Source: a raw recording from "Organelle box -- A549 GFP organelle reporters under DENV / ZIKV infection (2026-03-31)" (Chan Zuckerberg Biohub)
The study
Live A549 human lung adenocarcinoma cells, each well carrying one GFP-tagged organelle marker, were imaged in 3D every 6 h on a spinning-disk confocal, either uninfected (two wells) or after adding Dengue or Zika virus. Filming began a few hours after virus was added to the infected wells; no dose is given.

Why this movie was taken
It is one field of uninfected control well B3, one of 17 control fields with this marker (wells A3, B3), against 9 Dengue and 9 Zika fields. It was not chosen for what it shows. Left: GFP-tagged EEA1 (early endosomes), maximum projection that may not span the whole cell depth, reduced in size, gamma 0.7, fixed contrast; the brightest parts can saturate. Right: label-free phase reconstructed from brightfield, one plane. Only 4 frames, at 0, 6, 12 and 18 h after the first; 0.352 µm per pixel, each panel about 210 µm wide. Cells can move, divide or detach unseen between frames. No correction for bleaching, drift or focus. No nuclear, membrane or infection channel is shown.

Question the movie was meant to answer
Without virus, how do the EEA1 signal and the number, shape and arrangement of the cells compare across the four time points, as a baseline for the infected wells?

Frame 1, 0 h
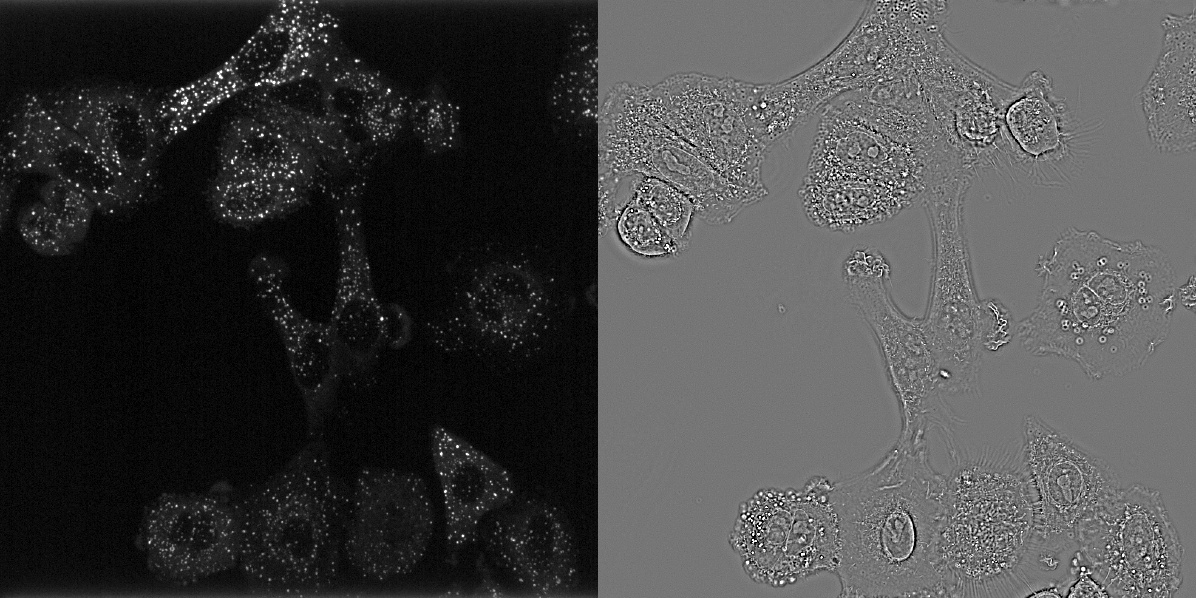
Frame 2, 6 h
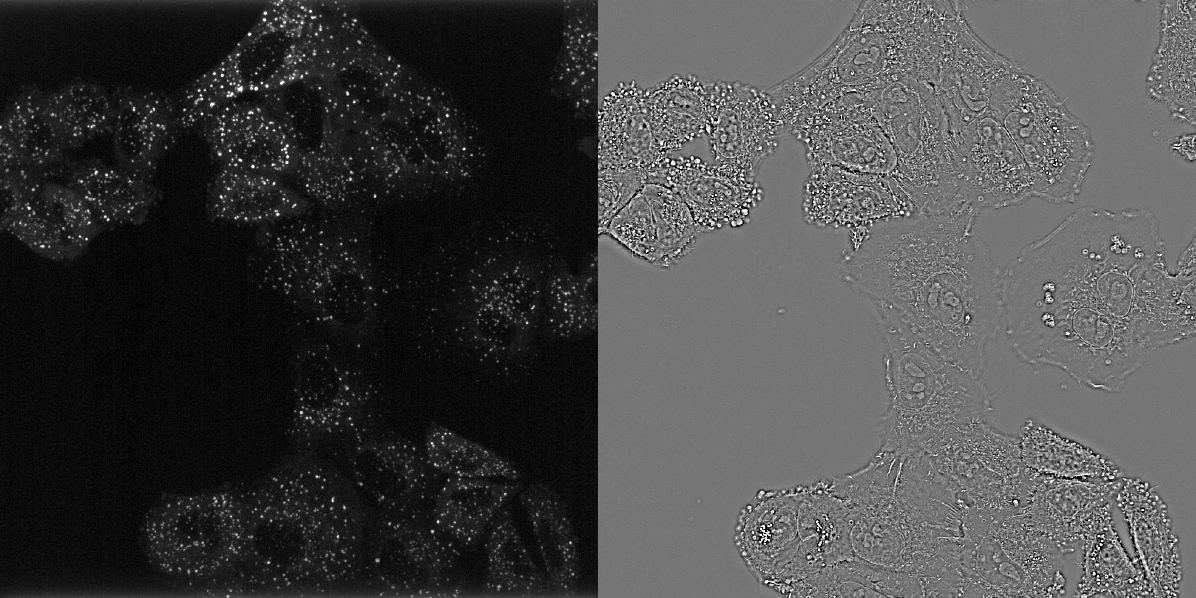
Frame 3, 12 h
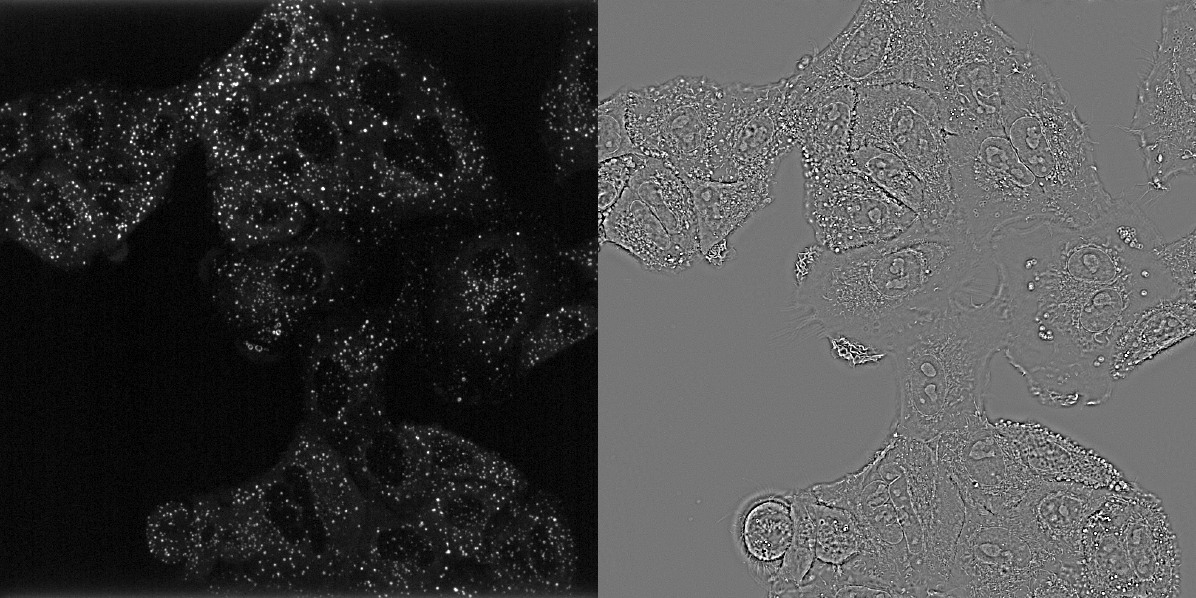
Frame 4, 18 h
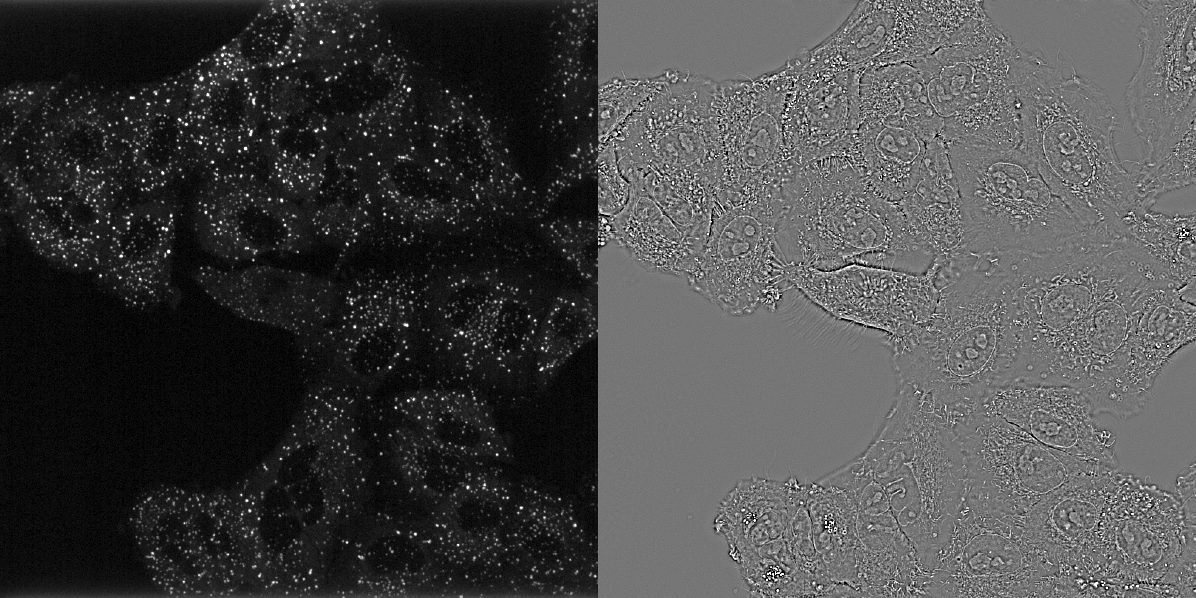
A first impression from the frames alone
Early endosomes of a prometaphase cell carry little EEA1 while the cytosolic haze persists. Seen: the cell with rod-like chromosomes has only small, faint puncta over an even haze. Puncta in cells touching it on both sides are clearly brighter, so focus or bleaching across the field is an unlikely cause. Known: EEA1 needs active Rab5 and PI3P to stay on membranes. Inference: EEA1 may partly leave endosomes, or endosomes may fragment, early in mitosis. The haze is not stronger than in neighbours, so simple release of a large membrane pool is not shown. Fragmentation below the detection limit, or puncta lying outside the projected planes, fits equally well.

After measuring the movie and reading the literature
A dividing cell with dim early endosomes
In one lung-cancer cell caught as its chromosomes condensed, the dots marking early endosomes were about half as bright as in its neighbours, but most other dividing cells examined (13 of 16) did not show this.

The cell named by the first reader is in mitosis: at 18 h it shows radiating rod-like chromosomes, no nuclear outline, and retracted edges with fibres. Its early endosomes are dim. After undoing the display gamma, the median spot is 50 units against 97 and 119 in two neighbours. Of 342 non-overlapping interphase patches from six movies, only two have as low a bright-spot level, and none of 14 in its own frame. The visible spots are as sharp as elsewhere, the field does not bleach, and almost nothing is saturated. The observation holds for this one cell. One detail does not: the haze is about twice that of one neighbour and 1.8 times that of the likely predecessor.

Is this a property of mitosis? The counts mostly say no. Four of 17 rounded, dividing or nucleus-free cells are dim, and three of eight with visible chromosomes; without the target, three of 16 and two of seven. That exceeds the 16 of 342 interphase patches, but barely (p about 0.045), in an unblinded, post hoc comparison of cells with patches; a rank test for the 16 gives p=0.06. In uninfected wells only one of nine cells besides the target is dim, and it shows no clear chromosomes. Chromosome-bearing cells in uninfected1_4, ZIKV_1 and the main movie have ordinary or bright spots.

Was the cell already dim? A flat nucleated cell in the same place 6 h earlier had brighter spots and at least twice the punctate signal. Its identity is inferred. Two other cases point the other way: the cell preceding the dim ZIKV_1 cell was already dim, and one of two cells lying where the dim frame 1 cell had been is still dim 6 h later.

The mechanism is untested. Total GFP did not rise, so release into the cytosol is not shown. A projection of unknown depth, in a cell that is thickening, could hide bright endosomes, raise the haze and account for some or all of the effect. Less EEA1 per endosome is my leading reading, at about 40 %; prior low brightness and geometry remain serious rivals.

No paper accompanies the record. The nearest paper opened shows that spindle-associated RAB5 vesicles overlap less with EEA1 in mitosis. Reviews and drug work make lower PI3P plausible, while EEA1 endosomes are described in dividing cells. Older partitioning papers, unread, may hold the answer. What is left as new is a single dim cell, worth a z-stack check.

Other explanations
1. Low reporter or small endosomes before mitosis (about 30 %). For: the ZIKV_1 cell in the dim cell's place 6 h earlier was already at the 1.1 percentile (120, then 54); two nucleated cells lying where main frame 1's dim cell had been were 190 and 126 at 6 h, one still at the 1.3 percentile; dim interphase patches exist (16 of 342). Against: target haze is ordinary and its likely predecessor was brighter. 
2. Geometry or projection (about 25 %). A retracting, thicker cell raises haze per pixel and lowers the ratio; the brightest endosomes may lie outside the projected planes. For: z-range unknown; density is 25-33 % lower; haze is about 1.8 times the predecessor's. Against: remaining spots are equally sharp, and other rounded cells show bright spots. This could have produced part or all of the effect. 
3. Large release to cytosol with EEA1 conserved. Total GFP fell (285 to 230; wide masks 397 to 259) and non-punctate signal was flat in tight masks (about 166 to 177) and fell in wide ones (about 230 to 199): no gain is shown. 
4. Bleaching, saturation, noise, shading (under 5 %): checks.

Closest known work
Nearest opened: PMC6163544, U2OS with YFP-RAB5. In mitotic cells, RAB5 vesicles on the spindle overlap less with EEA1 staining than vesicles in the mitotic cytoplasm. Same: reduced EEA1 association with some early endosomes in mitosis. Differs: spatial comparison within mitotic cells; no mitosis-interphase brightness comparison in the passages read. Left as new here: one A549 cell with dim EEA1-GFP spots across the whole cell. 
PMC4756281 (opened): review; early endosomes disperse at mitotic entry. PMC6358306 (opened): review; Cdk1/Cdk5 phosphorylation of VPS34 T159 decreases its activity, a possible mechanism. PMC8946653 (opened): VPS34 inhibition released about 89 % of EEA1 from endosomes in an hour; interphase drug experiment. PMC12852427 (opened): stains EEA1 in dividing cells and cites PML bodies associating with EEA1 endosomes in mitosis, so these persist; brightness not reported in the passages read. PMC7808676, PMC6855566, PMC8909281 (opened): no such measurement in the passages read. PMC4111721: not in the open collection. Bergeland 2001 and Dunster 2002 were seen only as citations and may already contain the result.

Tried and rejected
Rejected: defocus of the visible spots, noise, bleaching and saturation; a rule that mitotic cells are dim (4 of 17); a demonstrated rise of total cytosolic GFP. Withdrawn: the haze-normalised ratio as evidence in cells near the top or bottom edge. An imaging edge band lifts background there (5th percentile about 40 in the outer 10 rows, 7-16 in rows 20-40 and 560-578, 0-4 mid-frame). It affects the low ratios of DENV_6 frame 2 top, DENV_6 frame 4 and ZIKV_1 frame 4 bottom. Bright-spot level, with local background removed, is used instead; it is not low in ZIKV_1 frame 4 (202) or DENV_6 frame 4 (190). Several of these cells, and the ZIKV_1 frame 2 dim cell, touch or are cut by the image edge.

